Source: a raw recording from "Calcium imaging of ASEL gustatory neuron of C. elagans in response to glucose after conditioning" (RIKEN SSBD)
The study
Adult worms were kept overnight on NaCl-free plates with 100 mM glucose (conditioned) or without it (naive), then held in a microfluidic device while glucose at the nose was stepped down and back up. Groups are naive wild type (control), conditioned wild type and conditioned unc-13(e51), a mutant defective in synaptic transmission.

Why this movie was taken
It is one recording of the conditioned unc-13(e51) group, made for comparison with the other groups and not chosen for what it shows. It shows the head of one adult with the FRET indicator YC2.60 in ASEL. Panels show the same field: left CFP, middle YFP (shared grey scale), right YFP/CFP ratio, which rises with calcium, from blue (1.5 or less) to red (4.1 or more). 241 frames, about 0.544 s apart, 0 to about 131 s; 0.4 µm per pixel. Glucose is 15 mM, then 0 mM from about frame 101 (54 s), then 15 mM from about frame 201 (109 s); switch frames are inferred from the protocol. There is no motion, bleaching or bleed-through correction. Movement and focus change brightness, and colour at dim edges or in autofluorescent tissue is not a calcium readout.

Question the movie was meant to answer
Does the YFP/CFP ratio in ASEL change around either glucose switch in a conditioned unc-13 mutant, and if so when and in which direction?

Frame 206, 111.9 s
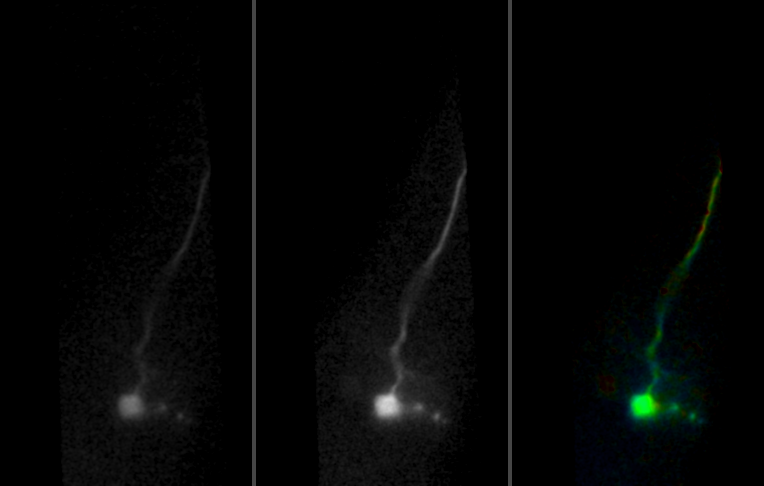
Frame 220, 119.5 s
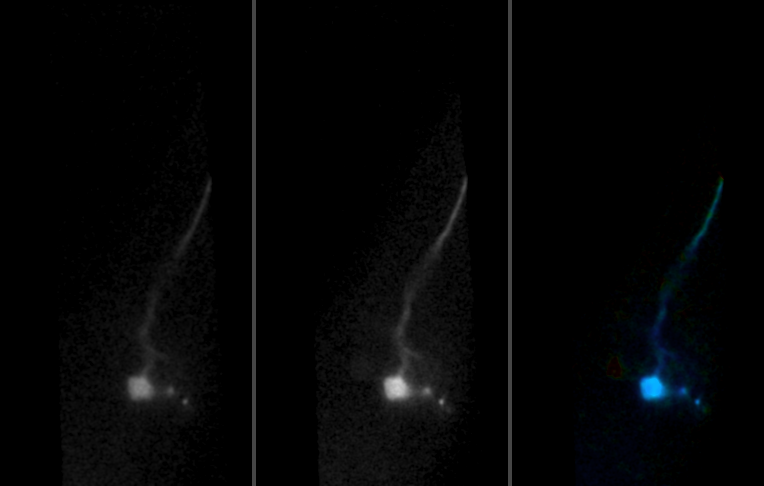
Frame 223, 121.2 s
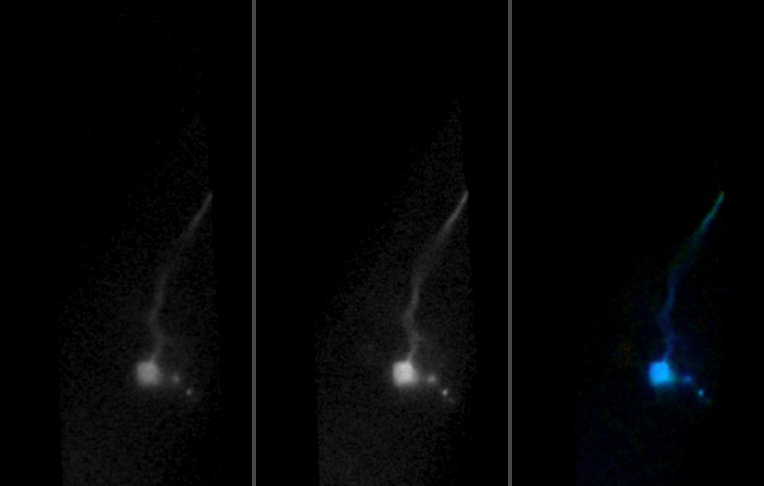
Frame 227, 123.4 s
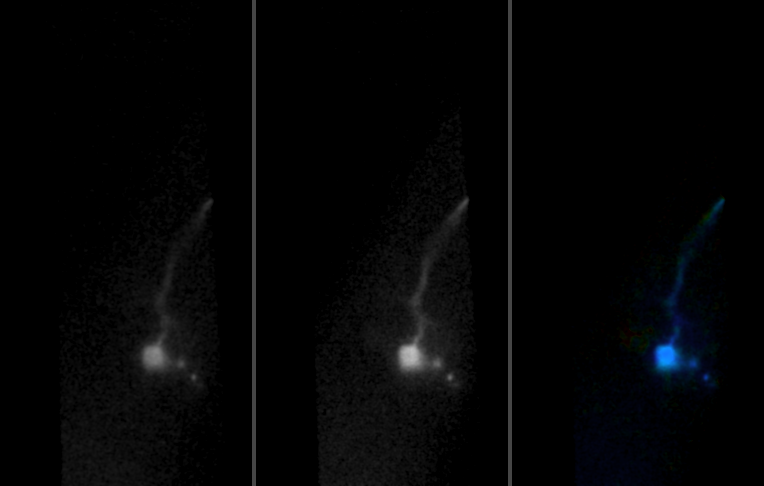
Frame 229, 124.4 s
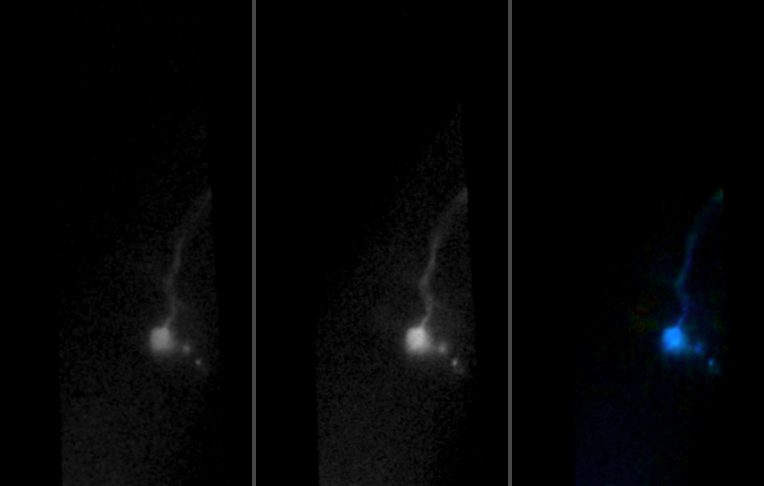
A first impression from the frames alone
ASEL falls below its earlier glucose baseline when the same glucose level returns. Seen: before removal, at nominally the same 15 mM glucose, the soma ratio wandered between about 2.2 and 2.65. After return it falls to 1.96 by 119.5 s, stays below 2 to the end, and the neurites are low too. Inference: history-dependent suppression such as an after-hyperpolarization, boosted calcium clearance after long activity, or a stronger response to a fresh upstep than to steady glucose. Established knowledge: preferential YFP bleaching can also lower a ratio. The notes found both channels dimming together along the plateau, which argues against bleaching as the whole cause. Low-ratio tissue haze around the soma also looks more prominent late and could contribute slightly.

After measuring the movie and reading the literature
Taste neuron ends below its earlier glucose baseline
In this worm, and clearly in one of five others examined, a calcium-sensor signal in a taste neuron fell below its earlier level when glucose returned; the likeliest reading, not proven, is that the neuron started above rest and was then switched off.

The ratio in ASEL does fall below its earlier 15 mM level in this conditioned unc-13 animal. It was 2.39 before removal, never below 2.19, and 1.82 at the end, with 26 of 26 frames after 215 below the earlier minimum. Fixed apertures, haze subtraction, dendrite and axonal spots agree. Among five other movies it is clear in one, marginal in two and absent in two, so it is neither unc-13-specific nor general.

Several tests are missing or went against a stronger claim. There is no steady-glucose or bleaching control, no voltage and only 22 s of recovery. The idea that all animals share a resting floor failed a variance test (p 0.16; 0.29 without unc13_5). In this movie late YFP falls 22-30% while CFP is -5 to +3%, and if every lost photon were bleached YFP the restored ratio would be 2.26-2.64, leaving little or no undershoot. My earlier statement that CFP rose by 8.5% was partly growth of the mask. Early fluctuations are not anticorrelated between channels, so early calcium activity is not proven.

Calcium still looks more likely than bleaching. The loss would have to occur within about 16 s of glucose return, after a flat baseline and a plateau that was nearly level until a late dip. In condWT_5 the same undershoot comes with CFP up 21% and YFP down 15%, as FRET requires.

My reading, at about one half, is that ASEL started above rest and the upstep switched it off. Four of six animals become unusually still after the return, and five of six end between 1.76 and 2.11. unc13_9, already quiet, returns near its own baseline; naiveWT_5 was near its final level before the first switch. But unc13_4 goes still without undershooting, and unc13_5 fits neither. An active after-effect remains possible: plateau size did not predict depth (rho 0.43, n=6), but six animals cannot exclude it.

Could processing produce it? The movies are background-subtracted, smoothed and displayed at 8 bits with gamma. These were applied to all frames, saturation was negligible in sampled frames and the result survives independent background choices, so they are unlikely causes. Imaging one plane of a moving head, without motion or bleaching correction, can affect the late brightness; nothing was averaged over animals.

The likely source paper, PMC10503759, reports that ASEL calcium rapidly drops on glucose return and plots group R/R0 that I could not view. What is left as new is a modest animal-to-animal difference in where that drop ends. ASER deactivation by salt increase is known.

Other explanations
1. Active history-dependent undershoot (after-hyperpolarization or boosted clearance), 0.22. For: it follows a 54 s plateau, with a small upturn at the end (+0.0046/s; +0.014/s in condWT_5). Against: unc13_9 had a comparable plateau (summed excess 62 vs 71) without undershoot, and depth does not follow mean plateau (rho 0.43, p 0.40, n=6). Too few animals to exclude.
2. Preferential YFP bleaching as the main cause in this movie, 0.12. For: late YFP loss with nearly flat CFP, and a restored end ratio of 2.26-2.64; plateau slope -0.0071/s over frames 120-200. Against: the loss would have to occur within about 16 s after the switch; the pre-step ratio is flat (+0.0005/s) and the plateau only -0.0015/s over frames 120-180, the rest being a late dip; condWT_5 shows the undershoot with CFP clearly up; unc13_9 shows no downward drift.
3. Focus, position or haze, 0.05. For: jump at frames 204-206, mask growth, late dimming of both channels. Against: fixed discs, haze subtraction, neurites and matched rows agree.
4. Unequal stimulus or early activation (different glucose at the nose, loading, light), 0.11. No flow marker; the switch time is inferred; not testable. Loading or light could also be what raised the starting level.

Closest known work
Nearest: PMC10503759 (opened, passages and Methods). Same: ASEL, YC2.60, glucose 15-0-15 mM, rapid drop on return. Left as new: the individual-animal fall below the earlier baseline (2 of 6 clear) and late stillness (4 of 6), neither found in the passages read.
PMC7834019 (opened, passages): ASER with YC2.6, deactivated by salt increase, decay affected by clh-1; other neuron and stimulus.
PMC8429449 (opened, passages): ASER hyperpolarizes to NaCl increases; model uses a delayed hyperpolarizing current; ASEL there responds to NaCl upsteps.
PMC6401061 (opened, passages): ASEL plateau depolarization and repolarization to rest with NaCl; no glucose.
PMC9142520 and PMC12208668 (opened, word search only): no ASEL undershoot found.
PMC6705685: not available.

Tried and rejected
Simple background, haze, position or mask artefact: rejected for the ratio. My first claim that CFP rose 8.5% with the channel sum conserved: withdrawn as partly mask growth. Shared floor by variance test: not supported. Undershoot scaling with plateau: not found, n=6. Bleaching as whole cause: unlikely on timing but not excluded by channel accounting in this movie. unc-13 specificity: not supported; condWT_5 shows it and two unc-13 animals do not. Paired fall over six animals: one-sided p 0.047, a post hoc test. First neurite script gave no output, replaced by a check.

